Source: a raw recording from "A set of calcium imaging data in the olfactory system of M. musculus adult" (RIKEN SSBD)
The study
The authors use in vivo two-photon GCaMP imaging at several levels of the adult mouse olfactory system to compare activity during nasal airflow (natural breathing, artificial sniffing or continuous flow) and during odors at several dilutions.

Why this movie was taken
It is one trial of a series with guaiacol (1:1000) and acetophenone (1:100) under periodic or continuous airflow; another trial has the same caption. Here: acetophenone 1:100, continuous airflow (both inferred from file labels); the odor itself may be pulsed. The signal is from mitral/tufted cells, inferred to be dendrites in glomeruli; GCaMP variant not recorded. Both panels show the same 509 x 24 µm strip. Top: fluorescence (gray, fixed contrast). Bottom: dF/F against the 47-52 s mean, 4 µm blur: black no change, red +30%, yellow +80%, white +150% or more, blue -25%, cyan -50%. Excerpt 47.0-68.8 s of a 76 s recording, 0.106 s per frame, each the mean of 3 scans. Stimulus times are not recorded; onset near 54 s is inferred from signals in sampled trials of the series. No motion or bleaching correction; detector offset not subtracted.

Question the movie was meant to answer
Does mitral/tufted cell fluorescence change around the inferred odor time under continuous airflow, and if so where along the strip, in which direction and with what timing?

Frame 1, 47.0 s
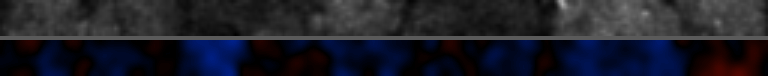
Mitral and tufted cells, the output neurons of the olfactory bulb, are shown here before the inferred odor onset, with uneven resting activity. The strip probably crosses several glomeruli: GCaMP-filled neuropil forms rounded territories tens of micrometres wide, separated by dimmer gaps, and small bright spots in the brightest one may be thick dendrites or cell processes.

In the mouse generally, sensory neurons expressing one receptor type converge on a glomerulus and release glutamate onto the apical tufts of its mitral and tufted cells. Periglomerular and short-axon cells shape that drive, so an odor can excite some glomeruli and suppress others. Many sensory neurons also respond to airflow itself, which normally locks bulb activity to breathing. Continuous flow should weaken that rhythm, and the trial asks how acetophenone acts on that background.

For now, calcium lies modestly below its 47-52 s mean in several territories, most clearly a dim one and much of the brightest, while the territory at the end of the strip beside the brightest is slightly above it. This frame belongs to the baseline period, so such deviations probably reflect spontaneous or airflow-driven fluctuation, plus noise or slight tissue motion. A single frame cannot show whether any rhythm persists.

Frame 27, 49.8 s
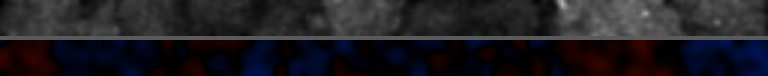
The mitral and tufted cells remain at rest, with calcium fluctuating around the baseline mean and no sustained response. The dim territory that was lowest at 47.0 s is slightly above its mean by 48.0 s and back near it by 49.8 s. The brightest territory goes from about 6% below to about 10% above its mean by 47.6 s, and several others, including the end region, also run slightly high between about 47.3 and 48.3 s. The moderately bright mid-strip territory makes the largest excursion, about 16% above its mean at 47.3 s.

These shifts span whole territories, which is broader than pixel noise should be after the 4 µm blur. Because several glomeruli drift upward together, part of the fluctuation probably reflects a weak input shared across them, from airflow-driven sensory neurons or the bulb network; the mid-strip territory's larger swing suggests local spontaneous drive as well. The small bright spots stay in place, so lateral movement contributes little, although axial movement is not excluded. No regular breathing-like rhythm appears from frame to frame, as expected if steady airflow has removed the sniff cycle; in trials of this series with sniff-like airflow, the brightest glomerulus swings by nearly 20% either side of its mean every 0.6 s before odor. This variability sets the level any odor response must exceed.

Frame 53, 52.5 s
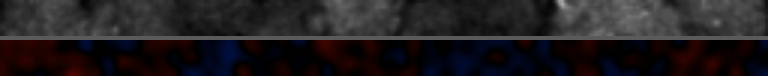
The mitral and tufted cells still show no sustained response, but the moderately bright mid-strip territory again swings as a unit. Its calcium signal is near the mean at 50.2 s, falls to about 16% below it at 50.7 s, rises to about 12% above at 51.6 s, and is back near the mean by 52.1 s. The swing is largest within that territory's borders, as expected if these dendrites share one glomerulus and its sensory input, so a brief lapse and return of airflow-driven or spontaneous firing is a plausible cause.

The brightest territory dips separately, by about 12% at 52.1 s, and recovers by 52.5 s, so the timing differs between glomeruli. However, most of the strip is slightly low at 50.7 s, so a weak common component, from shared drive or axial movement, is possible alongside the local fluctuations. With these excursions, an odor response will need to outlast about a second or clearly exceed 16%.

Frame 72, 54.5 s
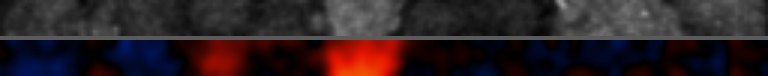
Acetophenone has probably reached the nose, because the mitral and tufted dendrites of the moderately bright mid-strip territory switch on abruptly. Until 54.4 s they stay within their resting range, falling slightly below the mean around 53.6 s. By 54.5 s their calcium is about 30% above baseline, reaching about 40% in places and clear of the earlier 16% swings, and the raw fluorescence brightens too.

The rise fills the territory and stops near its borders, as expected if sensory neurons of one receptor type release glutamate onto a shared glomerular tuft. A smaller rise, about 14%, appears in a separate patch of the dim region on the side away from the brightest territory, possibly a second, more weakly driven glomerulus. The brightest territory sinks about 14% below its mean at 54.3-54.4 s and is nearly back at 54.5 s; its resting dips are almost as large, so suppression is not established. Because the gain is local and the small bright spots stay in place, tissue movement is an unlikely cause; the timing fits the inferred onset near 54 s, but persistence is still untested.

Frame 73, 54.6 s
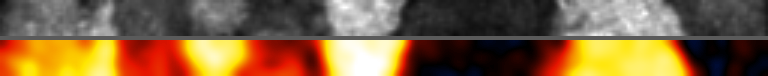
Acetophenone now recruits several glomeruli almost together: within one 0.1 s frame, calcium climbs steeply in the mitral and tufted dendrites. The mid-strip territory that led reaches about 150% above baseline. The patch that rose weakly at 54.5 s passes 80%, supporting its reading as a second responsive glomerulus. The brightest territory jumps from slightly below its mean to about 80-100%, and the one at the far end of the strip, also low before, to roughly 50-80%.

The leaders' head start of about one frame probably reflects more sensitive receptors or stronger sensory input crossing threshold first as odor concentration rises. So fast a rise suggests synchronous sensory glutamate release and bursts of dendritic spiking.

The dim stretch between the mid-strip and brightest territories and the region beyond the brightest stay near baseline, so the response is selective and a strip-wide artifact is unlikely. Gains near 30% between responsive glomeruli could be weak activation or out-of-focus light from active neighbours.

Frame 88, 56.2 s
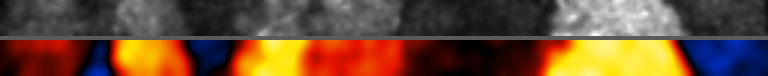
Acetophenone's initial shared burst splits into two kinds of response: some glomeruli adapt, while others fire in repeated bursts. At 54.8 s nearly all responsive territories are high together, the mid-strip one above 150%. That territory's mitral and tufted calcium then falls smoothly to roughly 35% by 56.2 s and the far-end one to about 15%, consistent with receptor adaptation, presynaptic inhibition or a fading effect of odor.

The brightest glomerulus instead peaks near 150% at 54.8, 55.5 and 56.0 s, with troughs near 45-50% at 55.2 and 55.8 s. Two smaller glomeruli follow it almost peak for peak: the one beside the mid-strip leader swings between about 30% and 105%, and the one between the far end and the early-responding patch falls close to baseline between bursts and reaches about 90% at 56.1 s. Their shared timing makes a common pulsed input more likely than bursting generated inside one glomerulus. The patch between these two is back at or slightly below baseline by 56.2 s, so scattered light from active neighbours does not account for the bursts.

The end region beyond the brightest glomerulus is about 12% low by 55.2 s and roughly 12-21% low afterwards, now a sustained suppression with small rises in step with the bursts. Periglomerular or short-axon cells could cause it, but so could reduced sensory drive: in glutamate imaging elsewhere, suppressed mitral/tufted signals nearly always came with reduced glutamate input (PMC8059884).

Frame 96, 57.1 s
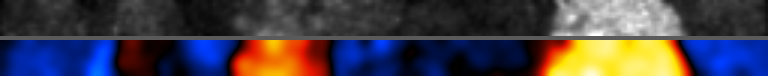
Acetophenone's response now narrows to three glomeruli that fire in bursts, while the early leaders switch off. Mitral/tufted calcium in the mid-strip leader falls steadily from about 35% above baseline to 10-15% below, and the far-end territory follows a similar course. Both now join the suppressed regions, so inhibition or loss of airflow-driven input probably adds to the adaptation.

The brightest glomerulus dips to about 50% at 56.3 s, reaches nearly 150% at 56.5-56.7 s, drops to about 40% by 57.0 s and has rebounded by 57.1 s. The territory adjoining the mid-strip leader dips and rises nearly in step. The one across the next suppressed gap lags by about one frame, reaching its trough at 56.4-56.5 s and peaking at 56.75 s; at 57.1 s it is therefore still in its trough, not dropping out.

Bursts have come every 0.6 s since the first at 54.8 s, so this is a rhythm rather than irregular firing. Three glomeruli keeping one beat points to a shared pulsed drive, such as odor delivered in pulses or residual breathing. The small delay could reflect a less sensitive receptor type, slower odor arrival at its sensory neurons, or local circuitry.

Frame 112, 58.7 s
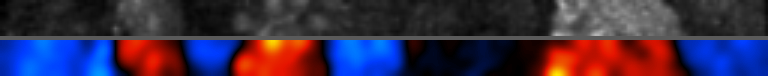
The three glomeruli still driven by acetophenone pulse together at about 1.7 Hz, one burst every 0.6 s. The brightest peaks at 57.2, 57.8 and 58.45 s, swinging between roughly 25-40% and 130-145%; the one beside the mid-strip leader swings between about 33% and 105% only 0.04 s later, and a thin oblique process there, probably a dendrite, brightens with each peak. The third returns almost to baseline between bursts and peaks near 85-95% about 0.1 s after the brightest, at full size in every cycle. A complete fall between bursts fits brief input that ends each time, whereas the other two keep a raised floor, as expected if their sensory neurons stay partly driven.

Pulsed odor delivery is the likeliest pacemaker. The interval matches the artificial sniff period used elsewhere in this series, a repeat trial and a guaiacol trial under continuous flow keep almost the same beat, and no such rhythm preceded the odor here. Breathing or a network oscillation would not be expected to keep the same timing between trials.

The far end and the former leader deepen to about 25-28% below baseline, while the region beyond the brightest stays low. The leader and the end region are lowest near the shared troughs, so inhibition timed to their neighbours' bursts is not evident; tonic suppression plus weak common drive or scattered light fits better.

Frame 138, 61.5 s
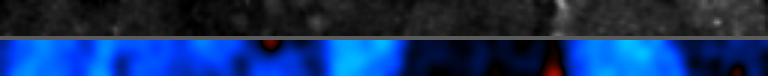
The acetophenone response collapses: after a last burst, the mitral and tufted cells of all three driven glomeruli switch off and drop below rest. The bursts keep their 0.6 s beat to the end, the brightest glomerulus reaching about 130% at 59.0, 59.6 and 60.25 s. The third still follows by about 0.1 s, touching baseline at 60.1 s and peaking near 87% at 60.4 s, so the drive remains shared until the last of ten bursts.

By 61.1 s the brightest and third are about 20-30% below baseline and the one beside the former leader about 10% below; all are lower still at 61.5 s, so this is not another trough. Odor removal after roughly 6 s is a likely cause; the undershoot could reflect adapted sensory neurons no longer supplying airflow-driven input, lingering inhibition or afterhyperpolarization. The former leader deepens to nearly 40% below.

The dim stretch stays within about 10% of baseline, which argues against bleaching. A slender process bordering the brightest glomerulus pulsed with it but declines more slowly and is still slightly above baseline, possibly a different cell's dendrite. Beyond it, the suppressed end region dips once more to about 20% below at 60.8 s, after its neighbour has already fallen, and then partly recovers. That fits release from lateral inhibition with a delay, or sensory neurons recovering once odor clears.

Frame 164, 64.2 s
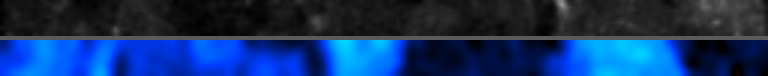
The most strongly suppressed mitral and tufted cells settle at a low level after the odor instead of returning to rest. The brightest glomerulus deepens slightly, to roughly 40% below baseline, and the former mid-strip leader holds just under 40%; the far end and early-responding patch stay about 25-30% low. The two smaller bursting glomeruli sit about 15-28% low, and the third is already easing, from about 28% to 20%. Drops this large imply these dendrites carried substantial calcium before the odor, probably from tonic firing.

Lasting about 3 s, the undershoot is unlikely to be a brief afterhyperpolarization alone. Adapted sensory neurons supplying less airflow-driven input, or prolonged inhibition, fit better. A change in the output cells' own firing is also possible: in rats, blocking the olfactory nerve left spontaneous bulb firing unchanged (PMC3166066). Which glomerulus is most suppressed is uncertain, because the uncorrected detector offset shrinks percentage changes more in dim territories.

The dim stretch flickers from about baseline to 10% below, and the end region stays within about 11% of baseline. The 0.6 s pulsing is absent in every glomerulus, so it needed the odor stimulus. The slender process's excess fades by 62.5 s, so its activity did not persist.

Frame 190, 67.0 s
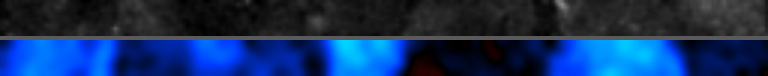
The post-odor suppression lifts in some glomeruli while others stay locked low. The mitral and tufted cells in the two smaller glomeruli that kept bursting, the one beside the mid-strip leader and the third, recover gradually from about 20% to roughly 10-15% below baseline, with some flicker. The early-responding patch between them, the far end and the former leader barely change, and the brightest glomerulus stays near 40% low, leaving it dimmer in raw fluorescence than the end region beyond it.

Recovery therefore does not simply follow how long a glomerulus was driven. Airflow-driven sensory input probably returns at receptor-specific rates, or inhibition decays unevenly. Such sharp differences between neighbours make bleaching or movement of the whole field unlikely causes.

The dim stretch rises slightly around 65.2 s and the end region around 65.6-66.1 s, each only about 3-5% above its mean and then back near baseline. These fall within resting fluctuations, so neither shows rebound excitation.

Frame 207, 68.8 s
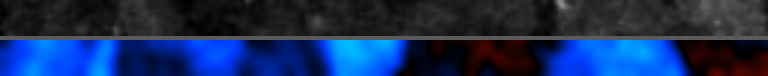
Acetophenone's after-effect outlasts this excerpt. About 8 s after the collapse, the mitral and tufted cells of the brightest glomerulus have eased only from about 40% to 35% below baseline, and the former mid-strip leader is still 37-39% low. The far end and the early-responding patch also stay low, probably through slowly recovering sensory input or prolonged inhibition.

The third glomerulus, near 10% below baseline, briefly reaches baseline at 68.5 s, then falls back by 68.8 s. The dim stretch is about 8% above its mean at the same moment, while the far end and the former leader hardly move. This could be a shared airflow-driven or spontaneous input reaching only excitable glomeruli, but one small blip cannot show that, nor full recovery. The end region drifts from slightly below to at most 7% above its mean, within its resting range.

Across the trial, acetophenone's effect is thus glomerulus-specific: rapid excitation that adapts or follows a 0.6 s beat, suppression of one region without clear excitation, and in most excited glomeruli a suppression lasting longer than the excitation.

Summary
Mitral and tufted cells collect sensory input in glomeruli, each normally fed by one receptor type, and local interneurons shape their output. At 47-54 s their dendritic calcium fluctuated around baseline by up to about 16%, without a breathing-like rhythm. At 54.5 s the moderately bright mid-strip glomerulus switched on, and within about 0.1 s several others followed, most peaking about 90-150% above baseline. Their time courses then diverged. The mid-strip leader and far-end territory fell below baseline by about 57 s, while three glomeruli gave ten bursts 0.6 s apart, one of them lagging the brightest by about 0.1 s throughout. The region beyond the brightest glomerulus was suppressed from about 55.2 s. After the last burst, at about 60.3 s, the driven glomeruli fell below baseline by 61.0 s, probably because odor ended. Two smaller ones partly recovered by 67-69 s, but the brightest glomerulus and former leader stayed roughly 35-40% low. Adapted airflow-driven input, prolonged inhibition or altered firing of the output cells could explain this; the movie does not separate them.

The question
Largely answered. Mitral/tufted fluorescence clearly changes near the inferred odor time. Excitation begins at 54.5 s in the mid-strip glomerulus and weakly in a second patch, spreads by 54.6 s to the brightest and far-end territories, and spares the dim stretch. By 57 s three glomeruli remain in bursting excitation while others are suppressed; at 61.5 s nearly all responsive ones are below baseline, and at 68.8 s the deepest still are. Local borders, opposite signs and lateral shifts below about a micrometre argue against bleaching or whole-field movement as the main cause. A repeat trial gives nearly the same pattern, whereas guaiacol under continuous flow drives a different set, with little change in the brightest glomerulus at onset, so the pattern depends on the odor and is not simply an airflow artifact. Without recorded stimulus times, true latency and the exact contribution of continuous flow remain unknown.

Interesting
1. Suppression outlasts excitation in several excited glomeruli, including the early-adapting leader, and repeats in a second trial. After acetophenone under sniff-like airflow, the brightest glomerulus soon pulses again with each air puff, yet under steady flow it stays low. Its sensory pathway may therefore still answer pulses while no longer sustaining tonic drive. The pattern is clear; the mechanism and the ranking of depths, which depends on detector offset, are uncertain. Image sensory terminals alongside mitral/tufted dendrites, vary odor duration, and stop airflow to see whether the same glomeruli darken.

2. Bursts at 1.7 Hz appear only during excitation. They match the series' artificial sniff interval, and repeat with nearly the same timing in another acetophenone trial and a guaiacol trial under continuous flow. Pulsed odor delivery is therefore the likeliest driver, rather than breathing or a network oscillation. Confidence is high for the rhythm, moderate for its source. The constant 0.1 s lag of one glomerulus suggests that odor timing alone can set glomerulus-specific delays without a sniff cycle. Record odor concentration and change the pulse rate.

3. The end region beyond the brightest glomerulus drops during the odor and recovers over one to a few seconds after it, without first showing clear excitation. This could be lateral inhibition, or direct loss of its sensory drive; glutamate imaging elsewhere found suppressed mitral/tufted signals nearly always paired with reduced glutamate (PMC8059884). Under sniff-like airflow the same region first rises by about 40% at odor onset, so its response depends on flow. Confidence is high for the timing, low for the cause. Image its sensory input, and block GABA receptors or silence short-axon cells.

